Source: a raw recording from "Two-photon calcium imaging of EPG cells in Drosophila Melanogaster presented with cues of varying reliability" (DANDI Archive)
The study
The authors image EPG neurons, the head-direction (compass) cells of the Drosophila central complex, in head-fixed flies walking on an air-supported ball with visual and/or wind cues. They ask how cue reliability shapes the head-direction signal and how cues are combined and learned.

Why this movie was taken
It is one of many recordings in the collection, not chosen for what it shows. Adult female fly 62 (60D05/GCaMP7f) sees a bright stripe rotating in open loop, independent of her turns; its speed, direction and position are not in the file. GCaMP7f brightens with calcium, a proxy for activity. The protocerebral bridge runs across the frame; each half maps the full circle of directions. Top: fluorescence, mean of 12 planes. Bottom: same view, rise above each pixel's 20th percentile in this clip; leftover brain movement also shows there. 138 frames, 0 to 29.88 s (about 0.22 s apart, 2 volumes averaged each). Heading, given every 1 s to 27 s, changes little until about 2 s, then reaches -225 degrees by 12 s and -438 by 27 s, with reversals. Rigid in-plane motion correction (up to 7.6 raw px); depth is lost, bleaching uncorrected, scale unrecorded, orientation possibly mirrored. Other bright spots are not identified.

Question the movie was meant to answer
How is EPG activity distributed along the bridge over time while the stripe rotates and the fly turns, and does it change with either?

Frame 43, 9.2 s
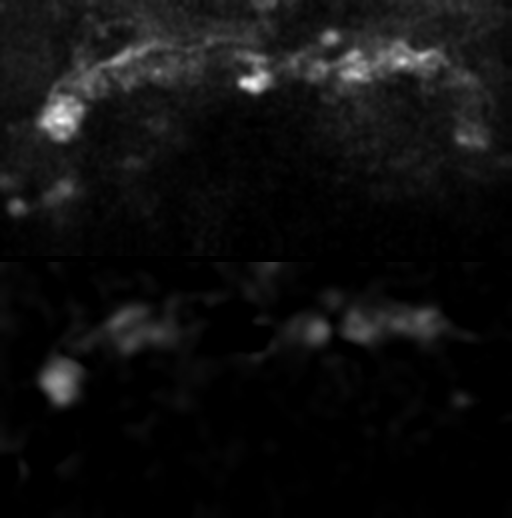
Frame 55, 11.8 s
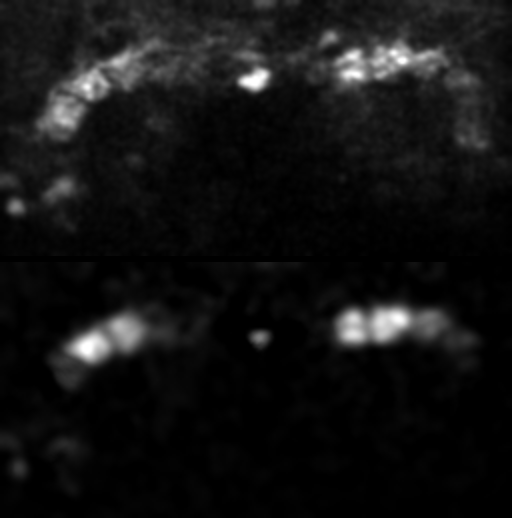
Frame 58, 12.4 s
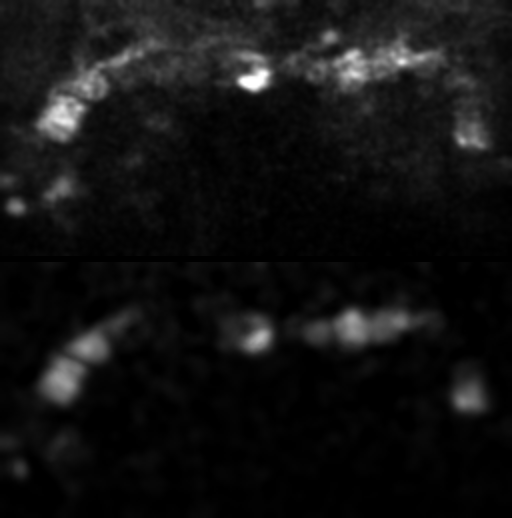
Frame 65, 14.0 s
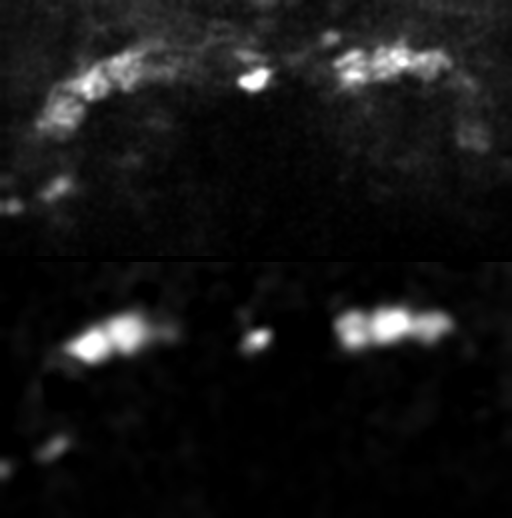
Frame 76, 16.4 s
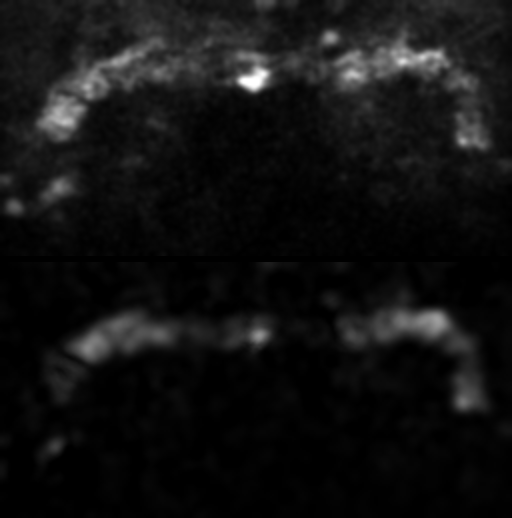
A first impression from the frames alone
The bump sometimes splits around a silent glomerulus instead of sliding. Frames: at 9.2 to 9.4, more faintly at 10.9, and again at 17.0 s, the outermost glomerulus is active and the third to fourth keep some calcium, yet the second between them is dark, although it was among the brightest shortly before (8.5, 10.0 and 16.4 s). The other half shows a medial and a lateral peak with a dimmer gap, clearest at 17.0 s. Simple GCaMP decay should not empty the brightest middle member first while its neighbour lingers. At 12.4 and 19.2 s the first and second are co-active, so a smooth mode exists too. Inference: two competing peaks with mutual inhibition, or adaptation of the most active EPGs, could open the gap.

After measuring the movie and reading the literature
Dark gap in fly compass mostly baseline subtraction
A segment of the fly's compass signal that looks switched off is in fact still glowing: the display subtracts a baseline that is too high for segments active most of the time, although a shallow dip, clearest at one moment, may be real.

The fly's compass cells form a ring, and each half of the bridge repeats it. The reader saw the bump break around a dark second glomerulus at 9.2-9.4, 10.9 and 17.0 s. The lower panel shows that. Were those cells quiet?

They were not. I undid the display gamma and measured the upper panel. The lower panel subtracts each pixel's 20th percentile. The second glomerulus (L2) and its partner in the other half (R3) are above 15% of their range in 87% and 91% of frames, so that percentile is an active level for them; it hides 44 and 83 units there but 7 in the fourth glomerulus. At frame 44 L2 reads 101 raw units, its low floor is 64 and the subtracted baseline 108. Of 8 claimed frames, 5 show a gap above 0.1 dF/F with the panel's baseline and none with the 2nd percentile. So display processing made the blackness.

It did not clearly make all of the dip. I fitted one peak to each frame, subtracted the same percentile, and found gaps in 3 of 8 claimed frames in dF/F and 2 of 8 when each glomerulus is scaled to its own range. A single moving drive with GCaMP-like decay gave about half the displayed depth at frames 44 and 78. In own-range units a dip stays at 17.0 s in both halves (0.14-0.15 left, 0.18-0.19 right); at 9.2-9.4 s it is on the left only. A floor from later frames also leaves one. A faint remnant of the old position is therefore possible, and I put it at about one in five to one in four.

The proposed causes remain untested. L2 declines at about 0.5 s, no faster than decays elsewhere in this movie, and is back at 76% two frames later, so nothing here calls for inhibition or adaptation. The halves change together in ring order and local shifts are small, but depth movement cannot be checked in a mean of 12 planes. Frames 82-85 show that the measure can find two peaks in both halves.

The source paper uses a tenth-percentile baseline, fits one peak and drops poor fits; no passage I read reports a split. With that percentile, 2-4 frames here gap in both halves. The nearest opened paper describes old and new bumps coexisting in larger jumps. No other movie gave a clean test.

Verdict: a visible gap, not a silent glomerulus; chiefly a baseline artefact, with a small unexplained dip. Competition is not supported.

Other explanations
1. A real but shallow second peak at L4/R5, i.e. the old position persisting through a short jump. For: dip at 17.0 s in both halves in own-range units (2 of 8 claimed frames with both halves above 0.1); L4 stays at 39-41% over 43-45 while L2 falls to 19%; deconvolution at 0.3 s puts L4 at 48 against L2 at 11 in frame 43; one-peak models fall short by half. Against: no dip at p2 in dF/F, 0 of 8; none at 51-53; at 43-45 the right half does not share it. About 25-30%.
2. Mutual inhibition or adaptation silencing the most active EPGs. No direct test possible (no conductance or single-cell data). Against: L2 is not silent and returns to 76% two frames later. About 3%.
3. Loss of depth. Not excluded directly, since planes are averaged. Against: both halves change in ring order (L2-R3 r 0.91, L1-R2 0.88) and in-plane shifts are small. About 3%.
4. Light from the tract over L3: tract 48%, L3 body 27%, L2 18% at frame 44. It may add to the residual on the left but cannot explain the right half at 17.0 s. Minor.

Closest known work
Nearest: PMC9286743 (opened). In its ring attractor model, small shifts slide and large ones (beyond about 90 degrees) jump, the new bump appearing before the old fades; it says this matches Seelig and Jayaraman 2015 and Kim et al. 2017 (not opened). Same: old and new positions coexist briefly. Differs: here the step is only one to three glomeruli. Left as new if real: only a weak, brief persistence over a short step in 2 frames with both halves; not enough to claim.
PMC5440168 (opened): one E-PG bump per bridge half; no split within a half in the passages read.
PMC12321575 (opened): single-peak fits.
PMC9584540 (abstract only): multi-bump attractor theory.

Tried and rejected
First version of this report leaned on 28 fitted against 29 real gap frames: withdrawn, because most are in the first 20 frames and the match fails in own-range units. In-plane motion: rejected. Early-clip floor being a depth artefact: L4 and R5 floors are unchanged after frame 43 while L2 rises 64 to 81 and R3 80 to 108; consistent with incomplete decay, not proof. The other-movie gap counter: dropped, counts wraps. Positive control: frames 82-85 (17.7-18.3 s) show two separated peaks at p2 in both halves (frame 82 dF/F L2 1.71, L4 0.39, L5 1.09; R3 1.47, R5 0.39, R7 1.59), and the one-peak dF/F fit drops to R2 0.48 and 0.39 in 82-83 but recovers to 0.69 and 0.92 in 84-85. So the measure can see a real pair; it is a wider event outside the claim, its cause untested.

